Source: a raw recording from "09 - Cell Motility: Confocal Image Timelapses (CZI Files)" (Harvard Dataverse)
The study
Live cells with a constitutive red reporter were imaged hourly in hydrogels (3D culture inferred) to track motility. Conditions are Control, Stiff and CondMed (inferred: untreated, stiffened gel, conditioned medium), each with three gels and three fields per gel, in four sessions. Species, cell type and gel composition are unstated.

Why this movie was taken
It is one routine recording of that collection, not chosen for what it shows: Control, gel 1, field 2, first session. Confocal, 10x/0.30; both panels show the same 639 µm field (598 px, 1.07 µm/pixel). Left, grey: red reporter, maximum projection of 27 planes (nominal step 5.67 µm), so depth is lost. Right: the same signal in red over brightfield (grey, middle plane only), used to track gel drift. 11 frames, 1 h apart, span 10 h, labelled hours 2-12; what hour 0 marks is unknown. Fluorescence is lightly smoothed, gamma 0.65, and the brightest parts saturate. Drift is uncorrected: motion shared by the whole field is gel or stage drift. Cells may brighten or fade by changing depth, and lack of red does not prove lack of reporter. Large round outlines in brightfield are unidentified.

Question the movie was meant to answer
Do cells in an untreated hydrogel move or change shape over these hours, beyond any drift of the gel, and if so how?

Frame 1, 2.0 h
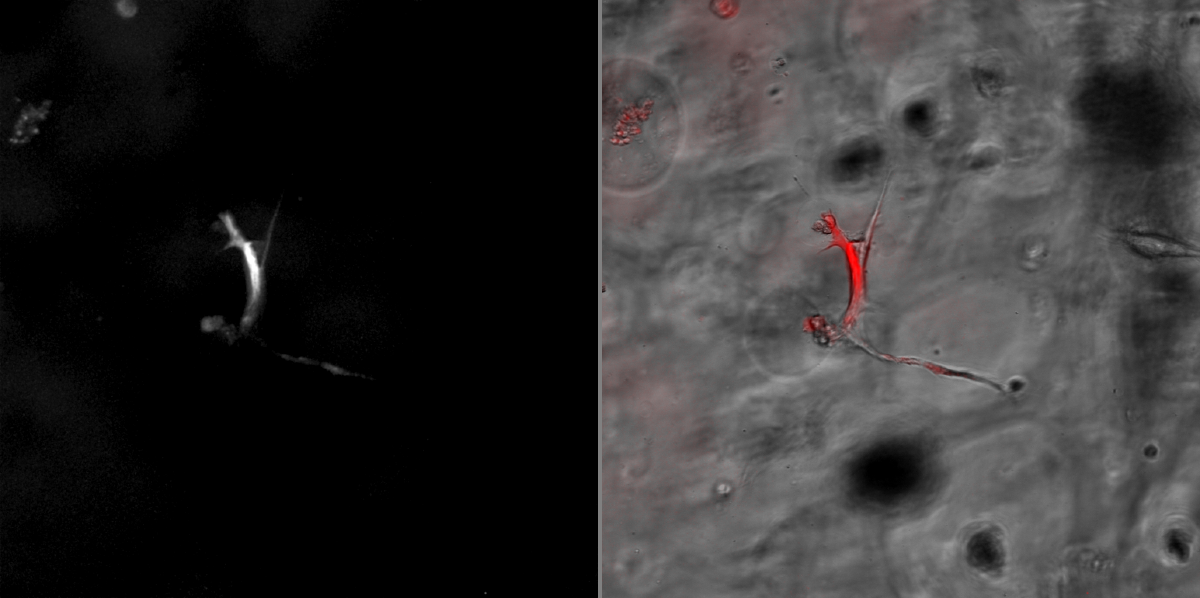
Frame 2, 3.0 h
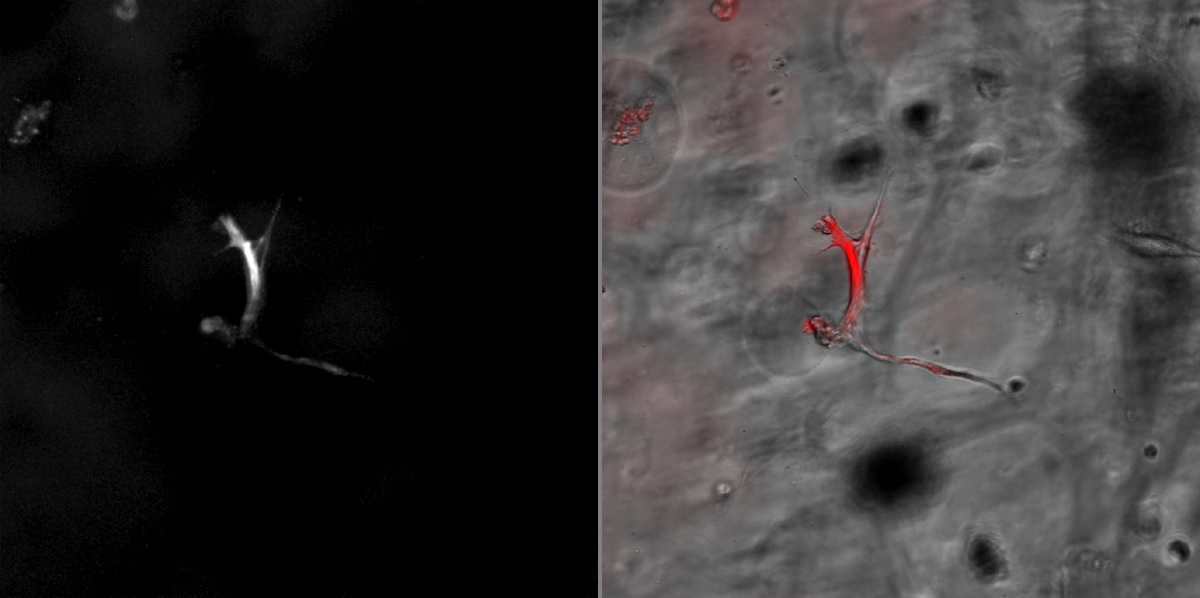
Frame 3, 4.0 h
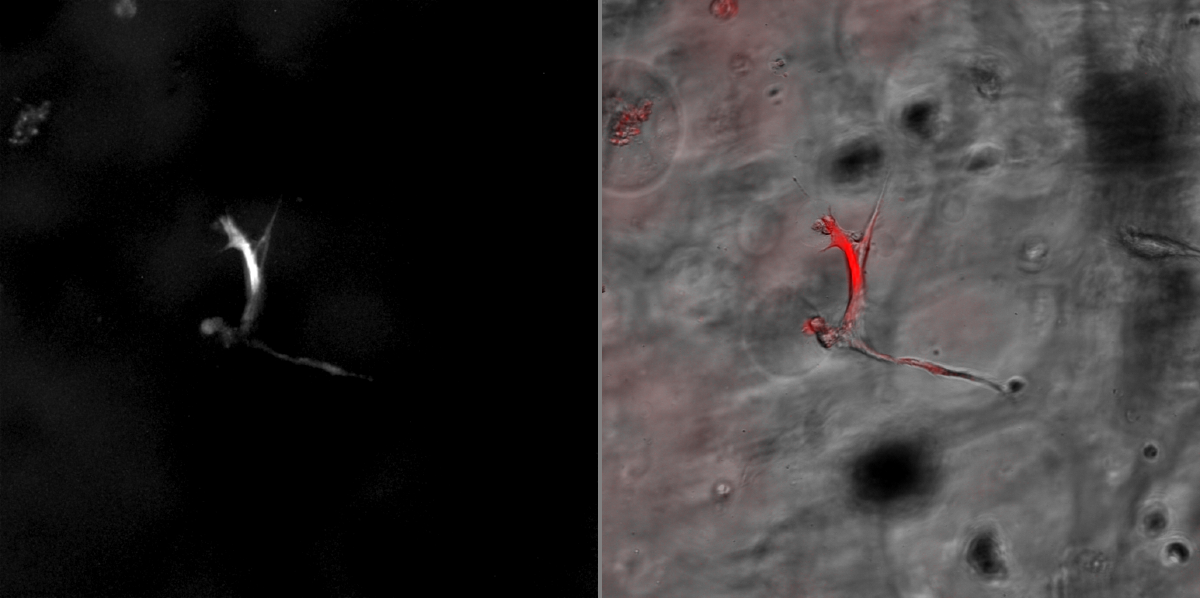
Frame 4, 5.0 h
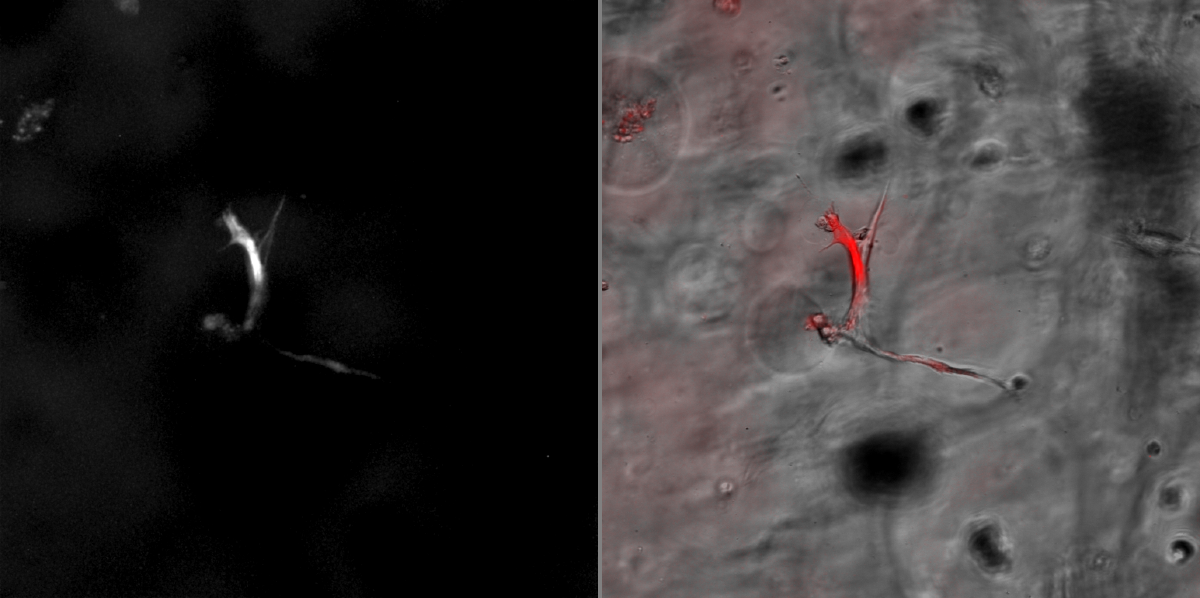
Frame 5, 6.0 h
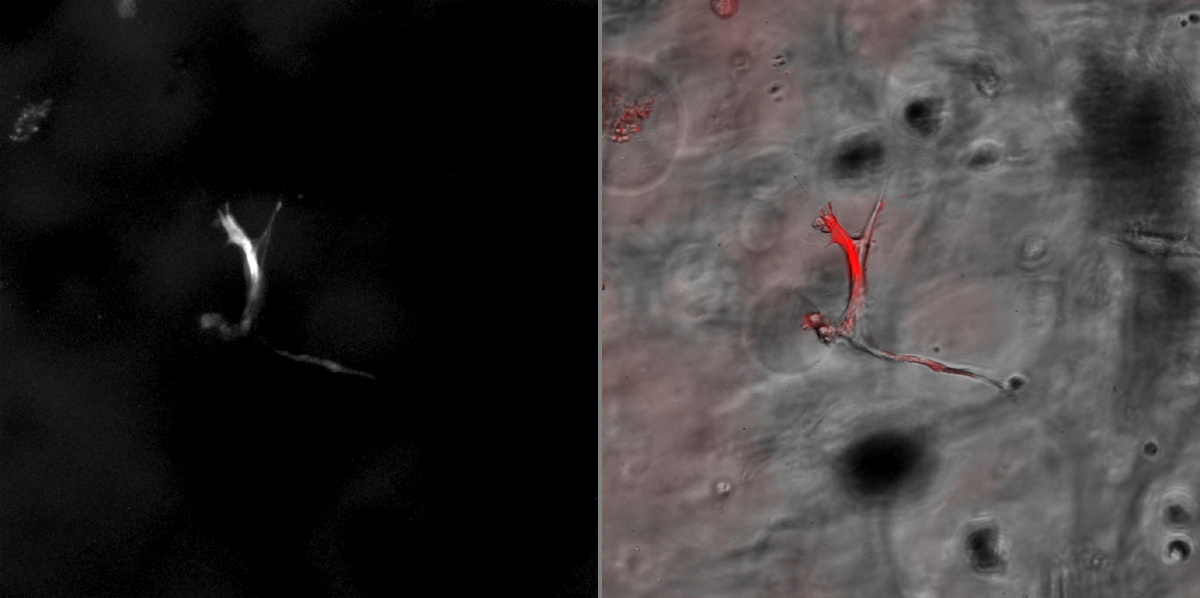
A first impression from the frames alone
A new dominant protrusion fills a path laid out hours earlier, with its end point fixed. Seen: the thread and its dark knob are present at 2 h without detectable reporter. Several short fingers precede a single spike at 8 h, which follows the thread almost to the knob by 11 h. The knob keeps its place within a micrometre or two. Established: cells can respread along retraction fibres and are guided by matrix strands. Inference: the cell chose its direction from a pre-existing track (its own old process, another cell's remnant or a gel strand) and did not explore new gel. If it is the cell's own remnant, this is a form of path memory in 3D. One cell only.

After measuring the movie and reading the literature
A cell arm regrows along an older thread
In an untreated gel, one cell sent a new arm along a thin thread that had been lying in front of it for at least six hours; the thread may be the remnant of an earlier arm, but who made it was not filmed.

What cannot be tested here: who made the thread (nothing was filmed before 2 h), whether thread and spike share an exact depth (red is a projection), and whether the thread steered the cell.

What is seen, in one cell: a broad front carries several short fingers and a side-spike that shrinks. About 20 um ahead lies a beaded thread, 24 um long, ending in a dark knob. For six hours it has no detectable reporter; the same measure rises to 14-20 grey levels once it fills, though clipping could hide dim signal. At 8 h one main spike appears. Its tip goes from 37 to 17 um from the knob, reaches it at 11 h and falls back to 13 um at 12 h. The spike overlies the early thread within 0.8 px. The knob keeps within 2.6 um, except at 10 h, when it cannot be identified. Projection cannot explain the brightfield sequence, which is a single plane, but leaves about 10 um of depth uncertainty.

Does it happen elsewhere? Among five in-focus movies, 14 newly filled areas were found automatically. By eye only two new arms are among them, this one and one in the neighbouring field of the same gel, and both lie on earlier brightfield lines. The main movie's right arm also withdraws at 10-11 h and returns at 12 h in the same place. That is three re-entries in two cells of one gel, with no counter-example. Another arm in the neighbouring field drains of reporter and leaves a thinning line behind. So arms here can leave lines and can re-enter lines; I infer that the thread is such a remnant.

Against this: the thread has no visible link to the cell in the first six frames. The automatic score for the main filled area was only at the 78th percentile of shifted copies, so that test does not show guidance. A simulation puts chance overlap at 1.5-5.7 %, but with a prior that I chose and a case picked afterwards. A gel strand and a live thin process both remain possible.

The reader's stronger wording goes too far: the cell did explore with several fingers, and choice of direction by the thread is inference.

The nearest known result that I opened is respreading of daughter cells along retraction fibres (PMC7614879); footprint-guided return (PMC8257581) and guidance by existing tracks in gels (PMC10980809) are also known. What may be new is a single-process, non-mitotic example in a gel. The record reports no results. The raw z-stacks and faster imaging with a membrane dye from before 2 h would decide.

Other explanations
1. The thread is a live, continuous, very thin process of this cell that thickens. For: a beaded fibre with a knob resembles an attached retraction fibre (established knowledge); clipping could hide reporter. Against: no line in the gap, frames 1-6. About 30 %; overlaps with the main explanation (own process).

2. Gel strand, crease or edge of the round outline. For: the visible thread ends at that outline. Against: beads and knob. Not tested with a matrix label. About 18 %.

3. Projection coincidence at different depths. Red is a maximum projection over about 150 um, so its depth is unknown. Against: thread and spike are both sharp in the single brightfield plane, which is not a projection. Depth of field at 0.30 NA is about 10 um (established), so not excluded. About 7 %.

4. Existing process tilted or moved into view. Against: brightfield fingers reorganise as red advances; drift is corrected. Hourly sampling misses the transition. About 3 %.

5. Chance meeting without guidance. Simulated straight spikes from this front (directions over 50 degrees) lie on both ends of the thread within 1 px in 1.5 % and within 2 px in 5.7 %. The prior range is my choice and the case was selected after the fact, so this does not establish guidance.

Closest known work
Nearest: PMC7614879 (opened at passages). Mitotic cells keep retraction fibres as a memory of interphase shape; daughters respread along them into the mother's footprint. Same: respreading along a thin remnant. Differs: after mitosis, on flat substrates in the passages read; here a gel, with no division seen in the movie.

PMC8257581 (opened at passages): MDCK cells on 1D/2D patterns leave long-lived footprints that bias them to visited ground. Same: path memory. Differs: whole-cell migration on flat substrate.

PMC10980809 (opened at passages): interfaces guide migration in 3D hydrogel; its introduction says microtracks may be inherent or arise by remodelling and guide initial direction. Same: guidance by existing paths. Differs: designed interfaces, no reuse of one cell's own track.

PMC3857815 (opened at passages): migration in degradable PEG gels; says cell tracks would enable non-proteolytic motility. No refilling passage seen.

PMC6158345 (passages): review; no such case in what was returned.

PMC4167701 (abstract only): lamellipodium cycles around filopodia shaft adhesions, flat substrate.

Left as new: only a possible 3D, non-mitotic example at the level of one process.

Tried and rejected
Gel drift as cause: too small and corrected. Knob tracking in frame 9: failed, not used. First knob template match: integer precision, replaced. Automatic gain/loss search: first run returned nothing, rerun worked; its ridge score does not by itself support guidance in the main movie. The search is blind to the right arm, which already held reporter early. CondMed Gel1 Image3 as vacated tracks: rejected, brightfield blurs as red is lost. Population alignment test: only two new arms, cannot be run. My earlier 5-10 % chance estimate was replaced by a simulation.

